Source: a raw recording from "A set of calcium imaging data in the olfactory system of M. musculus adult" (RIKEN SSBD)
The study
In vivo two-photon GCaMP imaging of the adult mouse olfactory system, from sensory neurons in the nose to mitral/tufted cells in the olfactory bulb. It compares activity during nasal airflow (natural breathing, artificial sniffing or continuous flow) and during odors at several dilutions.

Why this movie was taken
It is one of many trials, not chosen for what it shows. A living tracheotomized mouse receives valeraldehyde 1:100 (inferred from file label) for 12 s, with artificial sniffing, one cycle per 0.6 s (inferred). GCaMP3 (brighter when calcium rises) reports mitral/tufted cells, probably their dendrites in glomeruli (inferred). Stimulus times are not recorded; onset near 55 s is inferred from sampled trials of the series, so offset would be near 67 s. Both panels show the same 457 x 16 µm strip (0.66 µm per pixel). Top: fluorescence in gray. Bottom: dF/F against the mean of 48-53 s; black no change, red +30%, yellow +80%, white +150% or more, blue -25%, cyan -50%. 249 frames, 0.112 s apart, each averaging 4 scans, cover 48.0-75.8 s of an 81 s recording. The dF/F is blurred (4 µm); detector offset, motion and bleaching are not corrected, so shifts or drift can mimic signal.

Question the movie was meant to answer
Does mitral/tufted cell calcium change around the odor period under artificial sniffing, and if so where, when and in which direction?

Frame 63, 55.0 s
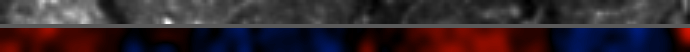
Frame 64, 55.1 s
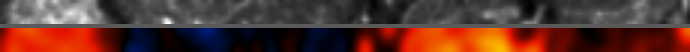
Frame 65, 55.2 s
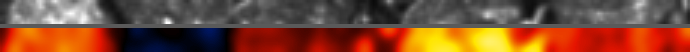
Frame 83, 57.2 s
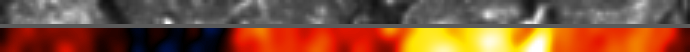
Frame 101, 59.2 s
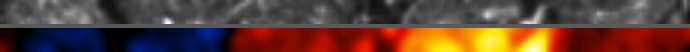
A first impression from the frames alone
One patch switches from excitation to deep suppression, and the suppression ignores odor offset for almost 2 s. Seen: calcium rises to about +50% by 55.8 s, falls through baseline near 59 s and settles at -35 to -40%, while the sniff ripple shrinks from about 9% to about 1%. When the excited regions miss their rebound near 67.2 s, this patch does not change. It holds its floor until about 68.7 s, then recovers level and rhythm together over several seconds. Known: receptor adaptation and periglomerular inhibition can each shorten responses. Inference: a simple mirror of odor concentration would turn at offset, so a slow state (strong adaptation, depolarization block of sensory neurons, or persistent inhibition) probably governs this glomerulus. Excitation that turns into silence could let a high concentration be coded by loss of a glomerulus. Earlier notes report other trials with the same suppression.

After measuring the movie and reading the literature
Odor excites, then silences, one glomerulus past offset
In one spot of one mouse's smell center, a 12-second odor first raises calcium and then drives it far below rest, and the signal and its sniff rhythm begin to return only about two seconds after the odor ends, in 4 of 4 trials of the same spot.

No sensory terminals, odor-free trials or dose series were available, so the cause of this effect is untested. What is seen is one patch in one field of one mouse, in 4 of 4 trials.

The patch rises to +55% at 55.7 s, crosses baseline at 58.6 s and reaches about -40% near the end of the odor. Its sniff ripple falls from about 9% to 1.5%. At offset, excited region D halves by 67.04 s and neighbour B rises within about one sniff. The patch leaves its floor only at 68.8 s, and level and ripple return together. The minimum here is shallow rather than flat. The other three trials have flatter floors near -45% and leave 2.5-2.7 s after D's half-fall. Shifts are at most 0.16 µm, nothing is clipped, and the gray panel agrees. Frame averaging, blur and the baseline window cannot produce a local, reversible loss; the excerpt does cut off the end of recovery.

The ripple shows that airflow drives this glomerulus at rest, and during the odor that drive, or the cell's response to it, disappears. Adaptation of the sensory input is the simplest reading. Outside the patch, stronger excitation goes with less ripple afterwards in 4 of 4 trials: D keeps 0.10-0.15, E 0.61-0.75, B gains to 1.36-1.68.

Several measurements went against me. The patch itself breaks this ranking: it is less excited than D, yet it is silenced during the odor and recovers its ripple (0.87-1.02). Excited patch C keeps 0.73-1.05. I had taken the patch's early onset as a sign of a sensitive receptor, but it already leads C and D by 0.05-0.07 s in clean-air sniffing, which cancels its lead over D. B ending above baseline hints at changed inhibition. I therefore give input loss about 0.5, bulb inhibition 0.28 and depolarization block 0.15.

The reader was right that a pure mirror of odor would turn at offset; a slow state is supported. The hold needs no latch, since silenced cells cannot reveal drive recovering below threshold. Coding of high concentration by loss of a glomerulus is untested.

The nearest paper I opened, PMC8059884, reports biphasic glomeruli and suppression that accompanies reduced glutamate. New here are the joint loss of level and clean-air ripple past offset and the lasting ripple loss in D. The likely source paper and three relevant papers could not be opened, so absence from print is not established. Imaging the sensory terminals of this glomerulus under clean-air sniffs after a long odor would decide.

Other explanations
1. Persistent inhibition in the bulb, about 0.28. For: PMC11908152 models falling output this way; PMC8474650 finds polarity changes in output only; B ends with level +6 to +9% and ripple 1.36-1.68 times baseline in 4 of 4 trials, as if released. Against: B is released within about one sniff of offset, A is not; inhibition would have to be local and self-sustained.
2. Depolarization block of sensory neurons, about 0.15. For: fast onset then silence; PMC6045664 proposes sodium-channel inactivation at high dose. Against: leaving block should re-excite, yet A shows no rebound above baseline in 0 of 4 trials' recovery. A desynchronised exit could hide it.
3. Residual odor on a sensitive receptor, about 0.05. C, D and E fall and B rises near 67.1 s. Evidence that A is the most sensitive patch is now weak.
4. Imaging artefact, about 0.02. Each frame averages 4 scans and the strip is 16 µm wide; averaging can shrink the ripple by a constant factor but cannot make it vanish and return. The colour-map blur (4 µm) is far smaller than the patch. The baseline window (48-53 s) sets zero but not the shape. The excerpt ends at 75.8 s, so final recovery is cut off. A single plane cannot exclude axial shift, but the loss is local, reversible and repeated.
5. Slow GCaMP3 decay as cause of the delay: rejected, D falls to baseline in about 1 s.

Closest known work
Nearest: PMC8059884 (opened). Mouse glomeruli with artificial inhalation; suppressed and biphasic glutamate responses (biphasic in 3.5% of glomerulus-odor pairs); mitral/tufted suppression nearly always with reduced glutamate. Left as new: within a 12 s odor, the loss of the clean-air sniff ripple together with the level, its hold past offset, and the lasting ripple loss in the strongly excited patch D. I did not see these in the passages read.
PMC8474650 (opened): output glomeruli turning from rise to suppression across repeated pulses (18/500), not seen in input. Differs: across pulses, not within one.
PMC11908152 (opened): sensitive glomeruli rise then fall with dose, explained by inhibition. Differs: dose axis; authors say it is not rapid adaptation.
PMC4585128 (opened): 30 s odor depresses glomerular test responses for minutes, attributed to the periphery. Differs: test responses, not resting ripple.
PMC6045664 (opened): chloride currents may limit receptor spikes by sodium-channel inactivation. Differs: axons, no post-odor silence in passages read.
PMC13116878 (opened): airflow-driven basal glomerular activity. Differs: no such switch in passages read.
Not openable: Lecoq 2009 (PMC6666444), Patterson 2013 on an odor 'afterimage' (PMC3761593), Banerjee 2015 (PMC4633092). Their titles point to overlap.

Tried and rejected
Early onset of A as proof of a sensitive receptor: withdrawn over D and weakened over C, because A leads both in clean-air sniff phase. 'Every excited patch loses airflow drive': rejected, C keeps 0.73-1.05 and A recovers. 'B merely regains its ripple': corrected, it ends above baseline. Strictly flat hold in this movie: rejected. Motion, clipping, colour-map error: none explains the drop. GCaMP3 decay: rejected. Single-exponential recovery: asymptotes of +18 to +34% in three trials make the time constants unusable. Trial independence by correlation of B: uninformative, dominated by sniff phase; the traces visibly differ.

